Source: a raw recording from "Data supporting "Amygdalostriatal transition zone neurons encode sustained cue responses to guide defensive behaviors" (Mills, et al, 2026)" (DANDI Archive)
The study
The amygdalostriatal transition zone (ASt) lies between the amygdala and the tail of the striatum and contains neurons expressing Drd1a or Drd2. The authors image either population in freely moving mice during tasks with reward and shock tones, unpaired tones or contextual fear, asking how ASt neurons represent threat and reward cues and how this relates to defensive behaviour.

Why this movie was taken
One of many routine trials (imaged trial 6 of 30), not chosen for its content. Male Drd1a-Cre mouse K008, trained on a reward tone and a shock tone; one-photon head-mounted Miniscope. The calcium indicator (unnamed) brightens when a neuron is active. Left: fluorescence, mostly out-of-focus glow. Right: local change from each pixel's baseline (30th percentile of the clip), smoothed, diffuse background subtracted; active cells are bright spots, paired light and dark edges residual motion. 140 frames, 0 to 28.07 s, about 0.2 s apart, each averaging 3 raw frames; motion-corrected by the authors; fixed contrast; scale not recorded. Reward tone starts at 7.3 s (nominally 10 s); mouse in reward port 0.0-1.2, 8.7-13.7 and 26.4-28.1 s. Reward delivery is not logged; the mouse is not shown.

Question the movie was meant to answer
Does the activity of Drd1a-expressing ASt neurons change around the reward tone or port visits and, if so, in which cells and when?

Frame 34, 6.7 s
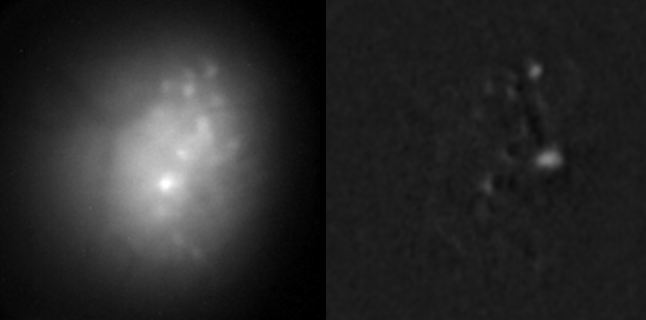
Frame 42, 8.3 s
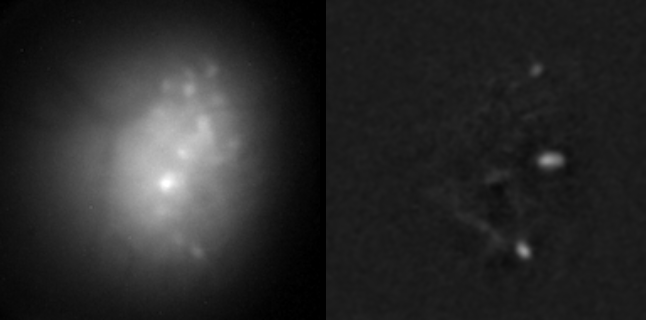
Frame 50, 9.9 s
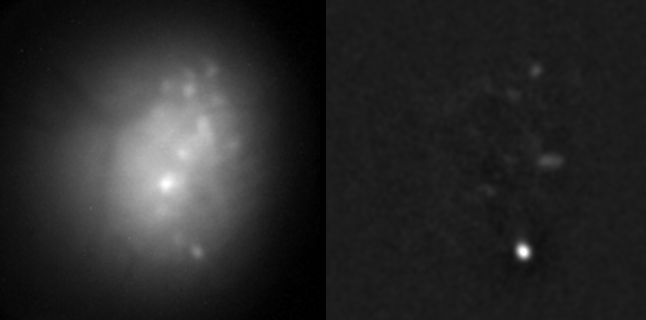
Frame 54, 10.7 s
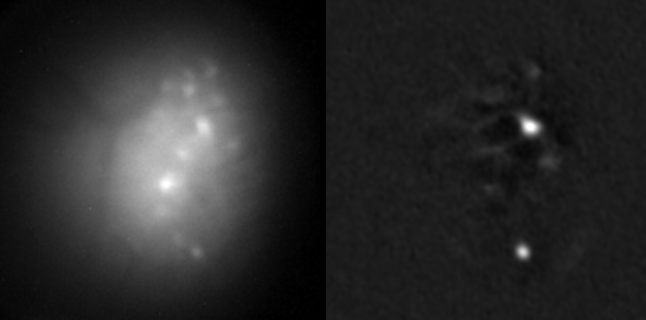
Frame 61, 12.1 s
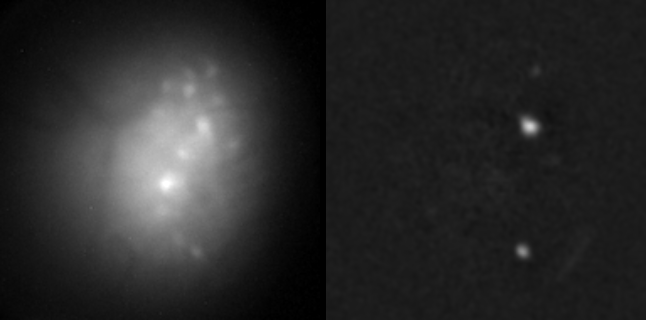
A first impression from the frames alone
Strong burst onsets repeatedly coincide with a tissue shift, even when the tracked body is still. The notes treat each shift separately; together they form a pattern. Light and dark edges appear or rearrange with the flank neuron (6.7-7.1 s), far-end neuron (8.3-8.7 s), third neuron (10.7-11.1 s), the pair (24.4-25.2 s) and the second burst (27.3 s), while most of the 12-24 s interval has little of either. The edges at 8.7 and 10.7 s look concentrated near the bursting cell, whereas those at 24.4-25.2 s cover most of the cluster. Three explanations are possible: the bursts accompany head or orofacial movements that body tracking misses, focus shifts enlarge some rises, or the motion correction locally warps the image toward a newly bright cell. The first would point to an action-related variable other than tone or port. The smooth decays that outlast the shifts argue that the calcium signals themselves are real.

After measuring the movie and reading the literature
Image jumps at bursts are not tissue movement
The picture shifts when some neurons light up, but in 4 of 5 bursts the camera's own fixed pixel pattern shifts with it, so the jump was added digitally, probably by motion correction misled by the brightness, and is not a hidden head movement.

What fails comes first. The reader's pattern, a tissue shift with every strong burst, is large in only 2 of 5 bursts. The first three carry steps of about half a display pixel, not clearly above chance (p=0.059), and before 24 s the cells' traces do not predict the shift (p=0.49). I could not reproduce the large shift by registering the cropped movie.

What holds is that the large image jumps are not movements of the brain. At 25.0 s, when the pair fires, inactive cells are displaced by about 4.9 display pixels (2.9 raw). The sensor has a fixed pixel pattern that cannot follow tissue. If the tissue had moved, it would slide over that pattern. Instead the two moved together: peripheral dots by (-3.8, +2.6), tissue by (-3.8, +3.1), and the faint texture of the dark periphery matched only after the same displacement. Across the five bursts, tissue and sensor moved together in 4; only the third neuron shows mainly real motion. Tissue-on-sensor motion at burst onsets is no larger than at shifted times (p=0.76). So the head-movement reading lacks support in this clip, although a movement too small to see is not excluded.

The cause is inferred. From 24 to 28 s the vertical shift follows the two cells' fluorescence (R2=0.98), starts in the same frame and decays with a similar time constant. Over the clip five cells explain 85% of the applied shift, more than any of 121 circular shifts, but narrowly. The paper used rigid NoRMCorre, so local warping is unlikely, and the Minian paper warns that sparse cellular activity can yield false shifts. 

In another session of this mouse, tissue and sensor again shift together by up to (-5, -6) pixels. Steps accompany 3 of 5 bursts, but two shifts begin before any tracked cell brightens, so another trigger may contribute. Four movies from other mice show no onset-locked shift. The claim covers one mouse and two sessions.

Undoing the shift keeps the bursts and removes false ones: a spot beside the pair falls from 15.2 to 0.1. Fixed-position traces near strong cells in this mouse may thus contain false rises; whether the paper's extracted traces were affected was not tested. The uncorrected video and the authors' shift log would settle the cause.

One remnant is a real movement of about 0.3-0.4 raw pixel at 10.3-10.9 s, the nominal reward time: one event, with similar movements elsewhere lacking bursts.

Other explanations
(a) Head or orofacial movement displacing the tissue, with bursts tied to it. AGAINST: tissue-on-sensor steps 0.05, 0.06, 0.48 and 0.01 px in 4 of 5 events and onset test p=0.76. FOR: 0.47 px (about 0.3 raw px) at the third neuron, 10.3-10.9 s, at nominal reward delivery (tone 7.3 s + 3 s), where undoing the shift worsens the edges; the pair's 0.48 px is comparable but may be contamination of the tissue estimate by bright cells. About 5% in general, about 50% for that one movement being real and event-related. A movement too small or too well corrected to see is not excluded. 
(b) Registration jumped for another reason (brief real jolt, background glow, template change). FOR: second-session shifts that precede tracked bursts. About 15%. 
(c) Focus change. AGAINST: burst amplitudes within 15% after undoing the shift and neighbouring rises vanish: (172,176) 15.2 to 0.1, (195,83) 8.7 to -0.7. About 3%. 
(d) Local warp. AGAINST: Methods say rigid; dark periphery moves as far as the cells. Diffuse streaks at the far-end cell at 8.7 s persist after undoing the shift, so are neither. About 3%. 
(e) Dots are lens debris. AGAINST: dense single-pixel texture moves too; dots part from tissue at 10.5 s. Matching dots across mice was inconclusive. About 3%.

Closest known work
PMC9205633 (Minian; passages opened), nearest: says that using cellular activity as landmarks is problematic when activity is sparse and differs between chunks, leading to false estimation of shifts. Same kind of failure. Left as new: only a documented instance in this dataset, with the sensor pattern as witness; no new biology. 
PMC9265215 (RTMC; passages opened): raw versus high-pass registration including rigid NoRMCorre; activity and background fluctuations make frames differ from the template; no shift tracking a cell in what I read. 
PMC9142688 (PatchWarp; passages opened): slow non-rigid two-photon distortion; different. 
PMC6305597 (opened): search words returned references only. 
PMC13592531 (source; passages opened): names the algorithm, does not discuss this.

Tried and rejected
Affine fit: no gain, so no zoom or rotation. Reproducing the shift by cross-correlation of the crop: failed in size; one script failed on a library argument and was rewritten. 'Shift points away from the bursting cell': angles 72, 46, 3, 20-39, 34 degrees, suggestive only, dropped. Matching dots across mice: no clear peak over flipped or rotated nulls; replaced by the texture test. Predicting the pre-24 s shifts from the three cells: failed, p=0.49. Onset-locked steps by an automatic detector: p=0.10 in the main movie (which found 4 onsets) and 0.051 in rec_16123045, so neither passes 0.05 by that method. PROCESSING: 3-frame averaging, fixed crop and enlargement cannot move tissue and sensor pattern together for seconds; the 3-frame smoothing applies to the change panel, while I measured on the intensity panel. The baseline subtraction turns the shift into edges and false spots but does not create it. The excerpt is 1 of 30 trials.

